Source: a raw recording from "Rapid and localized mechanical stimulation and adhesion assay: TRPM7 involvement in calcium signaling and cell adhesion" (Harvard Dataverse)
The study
The authors vibrate the gel beside single human umbilical vein endothelial cells (HUVECs) with a glass probe and record intracellular calcium. One series varies the gel coating to vary adhesion; another compares TRPM7 siRNA with non-targeting siRNA.

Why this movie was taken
It is one of many single-field recordings in the coating series, not selected for its content. The label FN is read as the paper's Low Fn condition: about 20 kPa polyacrylamide with 5% of the normal fibronectin and no crosslinker; no siRNA. Left: DIC. Right: same field, YPet/ECFP ratio of the Cameleon calcium sensor (higher = more calcium; blue <=1.5, cyan 2.0, green 2.7, yellow 3.7, red >=5). Brightness follows sensor fluorescence; colour in dim areas is unreliable. 40x widefield, 37 C; pixel size about 0.4 µm (inferred). 20 unevenly spaced frames over 394 s: frames 1-5 every 30 s (0-120 s), a pause, then frames 6-18 mostly 10 s apart from 219 s, and the last two 30 s apart. The stimulus (about 207 Hz, about 6 µm from the cell edge) fell in the pause; it is not filmed and the probe position is not logged. Fluorescence was smoothed and background-subtracted; no bleach or drift correction.

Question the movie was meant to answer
Does the calcium ratio in this cell differ before and after the vibration, and if so where, by how much and for how long?

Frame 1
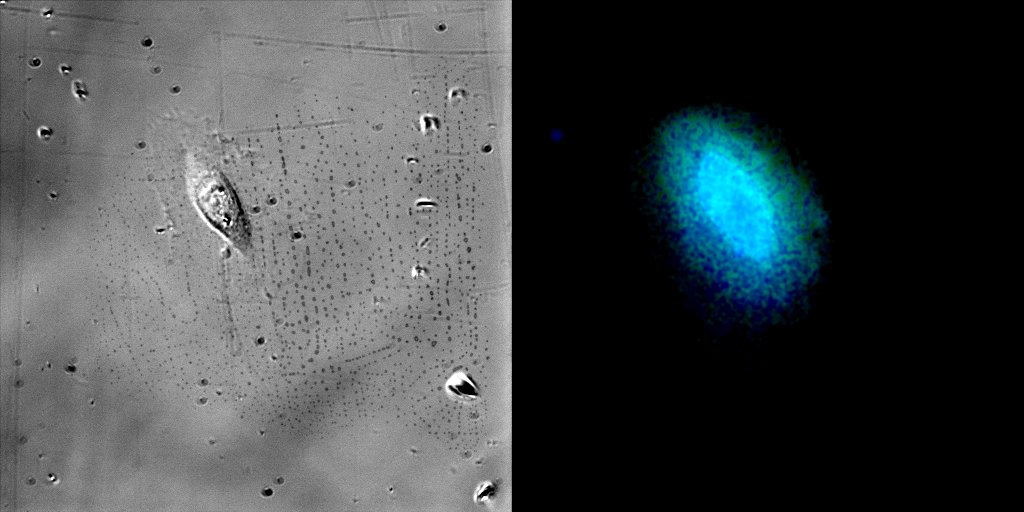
This is a single human endothelial cell whose grip on its substrate decides how much of a gel vibration it can feel. In endothelial cells generally, integrins bind fibronectin and couple it to actin, so substrate movement can pull on the membrane and open mechanosensitive channels; TRPM7 is the candidate tested in this study. Calcium entering that way, or released from the ER, is then removed by membrane and ER pumps. Cameleon reports the balance: calcium-bound calmodulin folds onto its partner peptide, bringing ECFP and YPet together and raising the ratio. Here fibronectin is sparse and not crosslinked to the gel, so force transmission is probably weak, and the experiment asks whether vibration still raises calcium.

Before stimulation, the cell is attached and spread more widely than its thick, granular spindle, roughly 45 µm long, suggests. A very thin lamella surrounds the spindle on all sides: sensor fluorescence fills an oval of about 80 by 60 µm, and faint edge flecks mark the same outline. The body holds a ratio of about 1.9, near the low end of the scale, consistent with resting calcium and working pumps. The slightly lower ratio mid-body is too small to call a calcium gradient. The dim lamella gives a noisy, mottled ratio with blur from the body mixed in, so only a change over a broad patch of it should count as a calcium signal. One frame cannot show whether this baseline is steady.

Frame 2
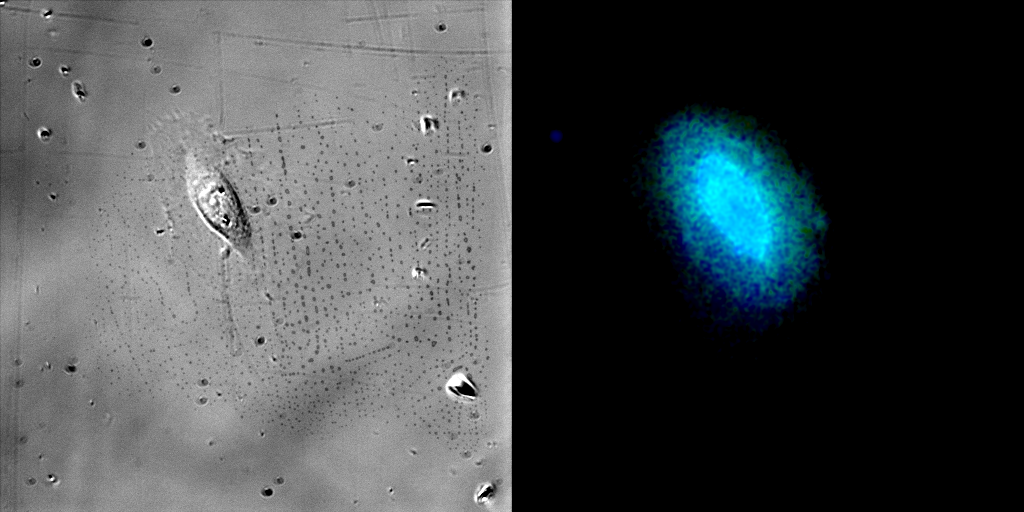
The cell is holding its calcium at rest: the ratio along the body is still just under 2, with no rise, spreading front or local hot spot, so leak into the cytosol and removal by the pumps appear roughly balanced. By the recording schedule this frame falls at about 30 s, still before the vibration. Endothelial cells can also fire spontaneous calcium spikes; none is caught here, though two samples this far apart could miss a brief one.

The slightly lower mid-body ratio recurs, so it is probably not just noise. It may reflect the thick nuclear region or the optics there, and is still too small to call a calcium difference.

The cell keeps its thick spindle body and the wide, thin lamella around it. The lamella beyond the blunt end looks crisper, with a fringed edge, and the flecks along its margin have shifted slightly, as small ruffles would. The lamella has not advanced, so I would not call this protrusion.

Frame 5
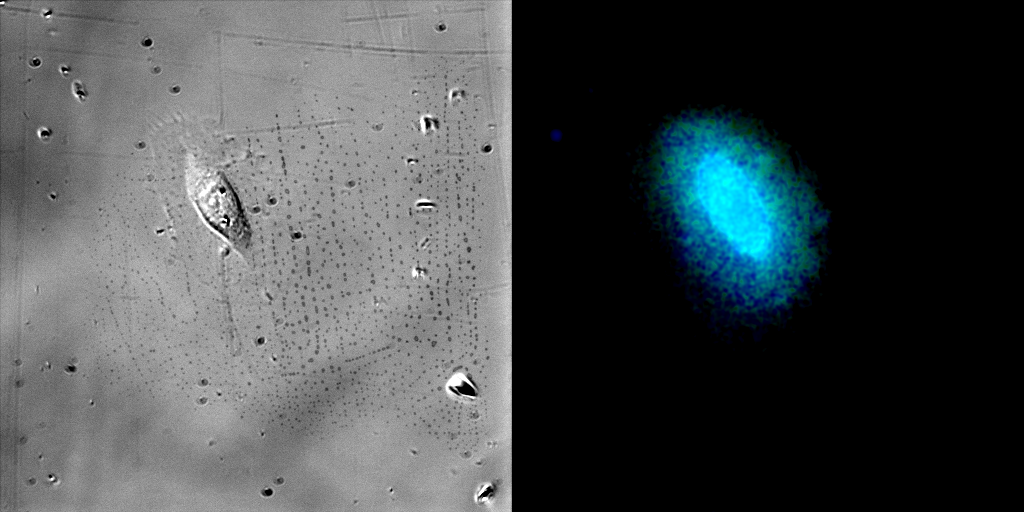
The cell keeps its calcium near rest through the last frame before the vibration (about 120 s by the recording schedule). The body ratio edges up by only about 1%, from 1.91 to 1.93, with no hot spot or travelling front. Endothelial calcium spikes in other work are usually larger and fall back within tens of seconds, so this is probably not a spike. A slight shift between leak and pumping could produce it, but so could unequal bleaching of ECFP and YPet, since bleaching is uncorrected. I would treat it as baseline uncertainty: a post-vibration rise this small would not count as a response. The lamella beyond the tapered end is just as steady, at a ratio of about 1.7 to 1.8, which gives a local baseline there.

The lower mid-body ratio persists while the body ratio drifts around it, which favours a fixed property of the thick nuclear region over a calcium event.

The cell is slowly withdrawing its lamella at the blunt end. The lamella's smooth arc has broken into a row of short spikes, and its fluorescent edge has crept inward by roughly half a micrometre since about 30 s. The flecks along the neighbouring margin change shape from frame to frame, so they are probably ruffles. The rest of the outline stays put, so the crisper edge noted earlier was not the start of protrusion.

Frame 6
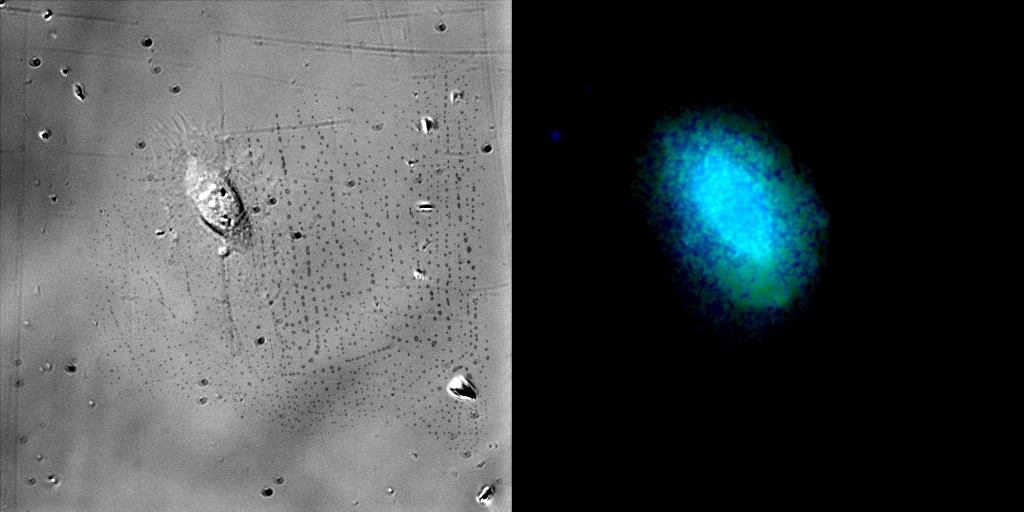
The cell shows a local calcium rise in its thin lamella beyond the tapered end in this first frame after the vibration (about 219 s by the recording schedule). The ratio there climbs from about 1.7 to 2.1, more than 20% above its own baseline, across a broad patch of roughly 700 µm², about a sixth of the cell. It is highest toward the edge and fades over about 25 µm toward the body, which stays near 1.92, and the far lamella does not rise. Nothing of that size appeared before the vibration. A refocus did occur during the pause and the lamella is dim, but a focus change or channel offset would not readily raise one side this much and leave the rest level.

Entry through channels on the most strained side, probably the side nearest the probe, would give this pattern. In earlier work on vibrated HUVECs, local responses lay close to the probe; spread across the cell needed IP3-driven ER release and actomyosin tension (PMC3203865). Here the signal has not spread, so amplification by the ER or force transmission through sparse fibronectin may be weak. Averaged over the cell's nearest third, the rise is only about 10%, and the peak may have passed unfilmed.

The lamella at the opposite, blunt end has withdrawn a further 1 to 2 µm, leaving long radial fibres, probably retraction fibres. The body's blunter tapered end may be largely refocusing.

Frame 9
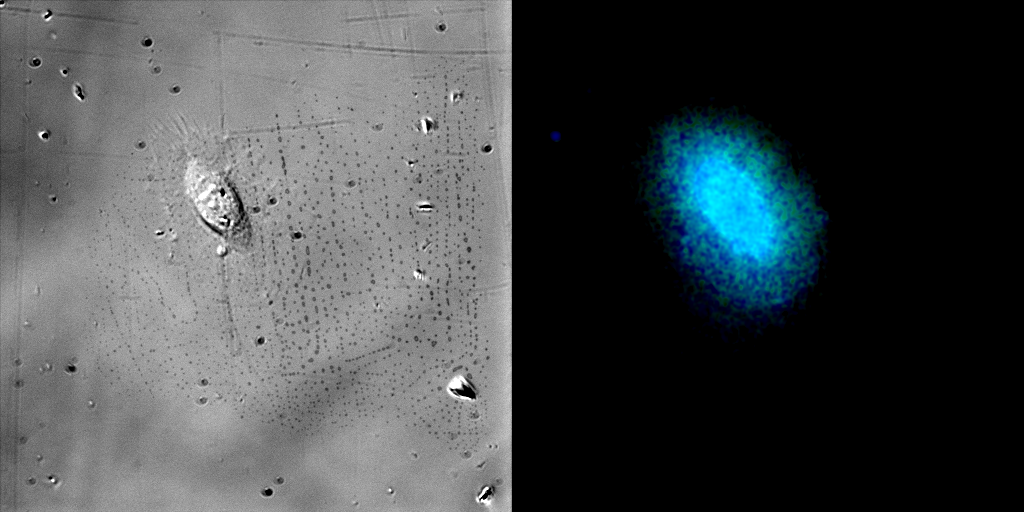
The cell is clearing the local calcium rise beyond its tapered end. In that patch of lamella the ratio falls from about 2.1 in the first frame after vibration to about 1.9 within 5 s, then to about 1.8 by about 244 s on the recording schedule, a few percent above its starting level. Pumps, and diffusion into the large body, could both lower it at this speed once channels close. Focus hardly changes across these frames and the rest of the lamella shows no matching fall, so a shifting background is an unlikely cause.

The signal does not spread as it fades. The body stays at about 1.9, with the mid-body slightly lower as before and no spike or front, so there is no sign that ER release or store-operated entry amplified the local rise. The vibration therefore produced a response confined to one side of the cell and nearly over within half a minute of the first view. Any larger peak during the unfilmed pause is unknown.

The lamella at the blunt end keeps creeping inward past its radial fibres, by about half a micrometre, which supports retraction. The thick body hardly moves, so the cell as a whole is not contracting visibly.

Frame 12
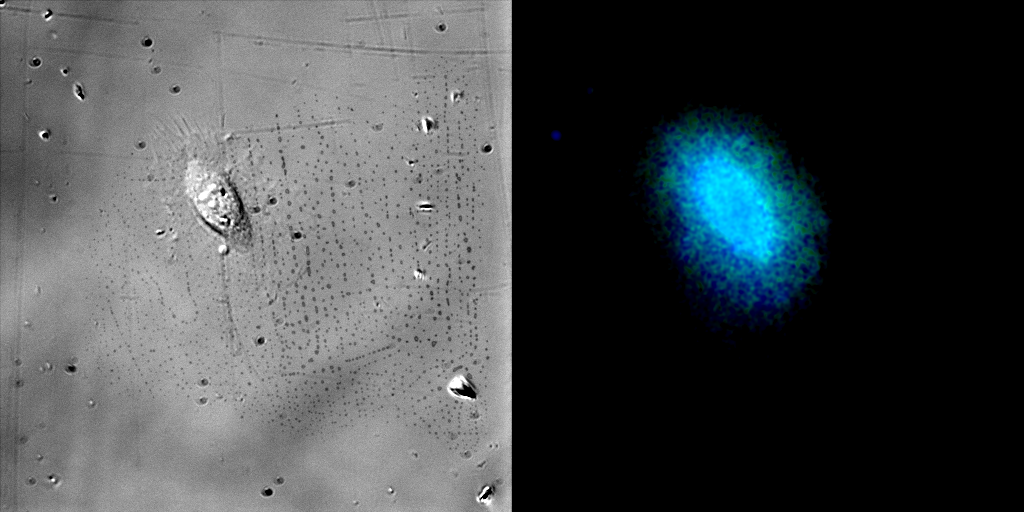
The cell is back at calcium rest everywhere (about 254 to 274 s by the recording schedule). The lamella beyond the tapered end has returned to its pre-vibration ratio of about 1.7, so the local rise took no more than about 35 s from the first view to disappear, and it does not recur. The body ratio stays just under 2, including the slightly lower mid-body, and differences between samples are no larger than flicker. In other endothelial cells, IP3-driven ER release can make calcium oscillate over tens of seconds to minutes. Nearly a minute of sampling every 10 s or so now makes rapid oscillations unlikely, though not slower ones. The fading patch shows that the sensor in this cell can report a rise, so the quiet body is more likely truly quiet.

The dim lamella now fluctuates in small patches with no trend, which sets the noise level that the earlier local rise clearly exceeded.

The spindle body holds its shape. The lamella at the blunt end continues its slow withdrawal, by roughly half a micrometre over these frames, and there is no renewed spreading.

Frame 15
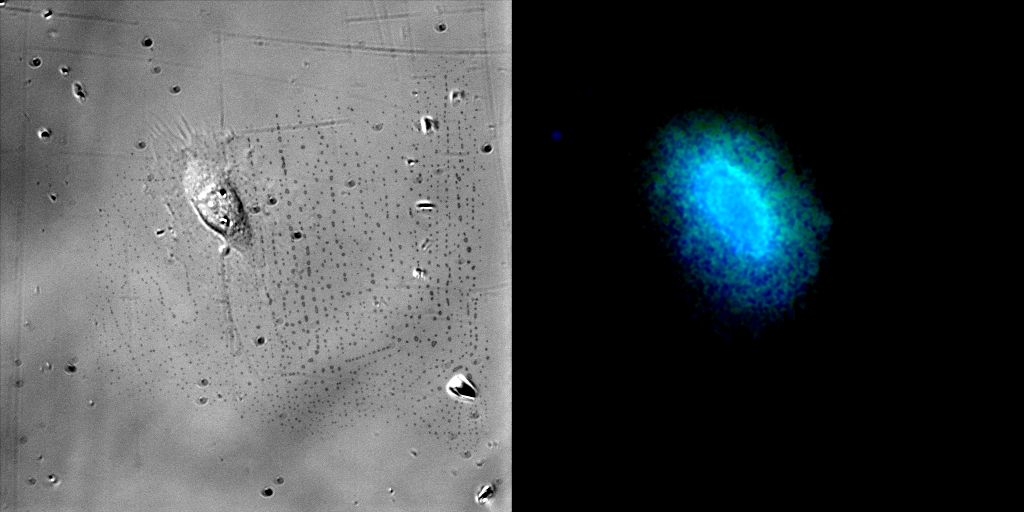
The cell shows no second calcium response as sampling reaches about 304 s by the recording schedule. Its body ratio remains just under 2 and the lamella that responded stays at baseline, with no spike or travelling front, so 85 s of post-vibration sampling has shown no late or slow wave of ER release.

The mid-body dip becomes more distinct in the last sample, against a slightly higher rim that is clearest along one flank. Entry through membrane channels could raise calcium at the edge first, but the rim is no higher than earlier body values and the centre looks slightly lower. A focus change or small ECFP/YPet misalignment at the steep cell edge is therefore more likely, and one frame cannot establish local entry.

The cell keeps withdrawing its lamella at the blunt end, by about 1 µm over 30 s, and the inner lamella folds toward the body between the radial fibres. This happens at resting calcium, so it does not need a sustained calcium rise. The crisper outline of the flank near the tapered end is probably refocusing, since the body itself holds its place.

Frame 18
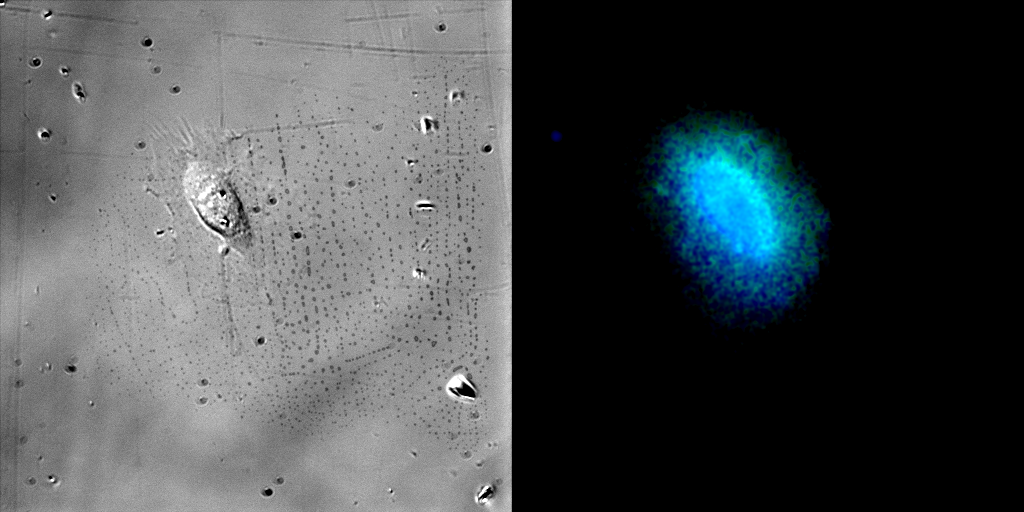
The cell stays at calcium rest to about 334 s by the recording schedule, so nearly two minutes of sampling have shown no spike, wave or plateau beyond the early local rise in the lamella. Its body ratio flickers just under 2, a few percent at most from its pre-vibration level. Leak and pumping therefore still look balanced, with no sign of store-operated entry holding calcium up.

The higher rim does not behave like local membrane entry. It evens out, then returns in the last sample along one flank while the opposite flank drops below the rest of the body. Channel opening on one side could raise that flank but would not readily lower the other; a slight ECFP/YPet offset would do both, which strengthens the misalignment reading. The early lamella rise differed: it was broad, one-sided and decayed steadily.

The spindle keeps its position while the lamella at the blunt end creeps inward a little further and its fibres shift with it. Small dark ruffles appear along the lateral margin, so the cell's edge is still active. Weak coupling through sparse fibronectin remains a plausible reason why the early rise stayed local, but this cell alone cannot establish it.

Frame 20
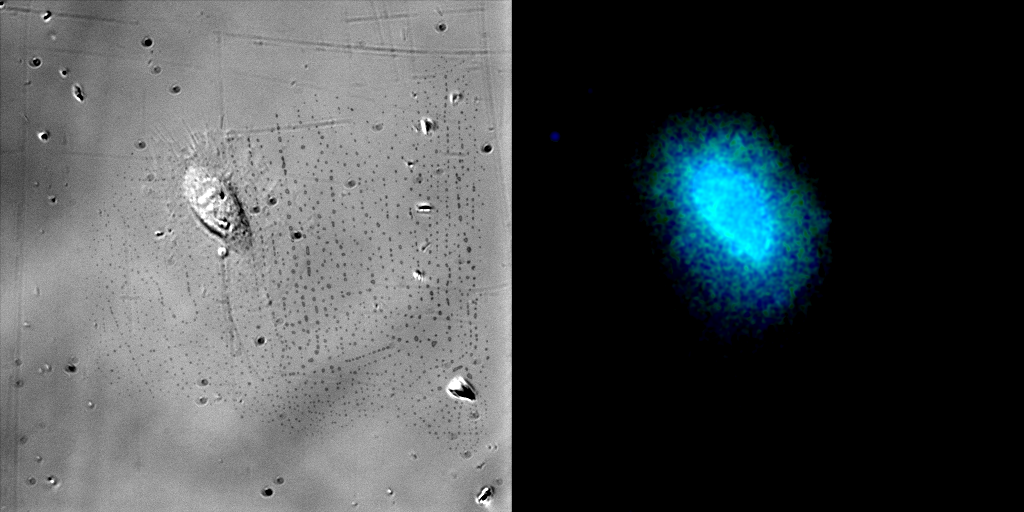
The cell ends the recording at calcium rest, its body ratio about 1.9 and within the spread seen before stimulation. Since the early local rise cleared, no sample has caught another spike, wave or plateau. The last two are 30 s apart, so a brief late spike could fall between them.

The flank that had dropped below the rest of the body recovers and ends slightly higher, while the opposite flank loses its edge. Such a small swap is hard to explain by channel entry on one side, and better fits a channel offset that varies with focus or drift.

The cell body shifts about 1 to 1.5 µm away from the retracting blunt end in this last minute, while the gel stays still. The lamella there pulls in by 1 to 2 µm and its fibres become fewer and finer. Together these suggest that adhesions at the blunt end are releasing and tension is drawing the body toward the end still anchored, though refocusing may alter how fine the fibres look.

For this cell, vibration was followed by a brief, local calcium rise in the lamella beyond the tapered end and no lasting change. Weak coupling through sparse fibronectin could explain why it stayed local, but so could little ER release, and no test of TRPM7 was made here.

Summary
This endothelial cell's grip on fibronectin determines how strongly gel movement can load its integrins, actin and membrane channels. Cameleon reports the balance between calcium entering the cytosol, through channels or from the ER, and removal by pumps.

Times follow the recording schedule. From 0 to about 120 s, before vibration, the cell was at rest: body ratio 1.91 to 1.93, and about 1.7 in the thin lamella beyond the tapered end. At about 219 s (label 104 s), the first view after vibration, calcium was raised in that lamella, to about 2.1. It fell to about 1.9 within 5 s and to baseline by about 254 s (label 187 s), without spreading. The body stayed at about 1.9 throughout. Small flank differences later fit focus or channel offset.

The cell is a thick spindle inside a thin lamella about 80 by 60 µm. It slowly withdrew this lamella at the blunt end, starting before the vibration, and its body shifted away from that end in the last minute.

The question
Yes, briefly and locally. Compare labels 83 and 104 s: the ratio rises by a little over 20% in roughly 700 µm² of lamella beyond the tapered end, probably the side facing the probe. Labels 124 to 187 s show it fading within about 35 s of the first view. The body and far lamella do not rise. Averaged over the nearest third of the cell, the rise is about 10%, close to the 10% cut-off for a non-responsive cell in the group's earlier vibration study (PMC3203865), so a whole-cell measure could miss it.

The patch is dim, so the size is approximate, and the peak may have fallen in the unfilmed period between about 120 and 219 s. The movie does not show whether channels or stores supplied the calcium, or whether TRPM7 was involved.

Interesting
1. The calcium rise stayed local. Stretch-opened channels may have admitted calcium that ER release did not amplify; in earlier work, depleting the ER or blocking phospholipase C left mainly local responses (PMC3203865). Sparse adhesion could also limit force, but in sibling recordings one low-fibronectin cell responded across its whole body and one fully coated cell only locally. The local rise is fairly certain, its cause is not. Faster imaging through the stimulus, with EGTA, thapsigargin or TRPM7 siRNA, would separate these.

2. The blunt end is retracting, at about 0.5 µm per minute before the vibration and about 1.3 afterwards, leaving radial fibres. Weak adhesions could be releasing. Because it began earlier and lies opposite the calcium rise, calcium is an unlikely trigger, though vibration might have sped it up. The retraction is fairly certain, the speeding up is not. Imaging paxillin, with unvibrated controls, would test it.

3. The mid-body ratio is a few percent lower in every frame. The nucleus could differ in calcium or sensor environment, but thickness or optics are as likely. The pattern is fairly certain, its cause is not. Confocal ratio imaging with a nuclear stain and in situ calibration would separate these.

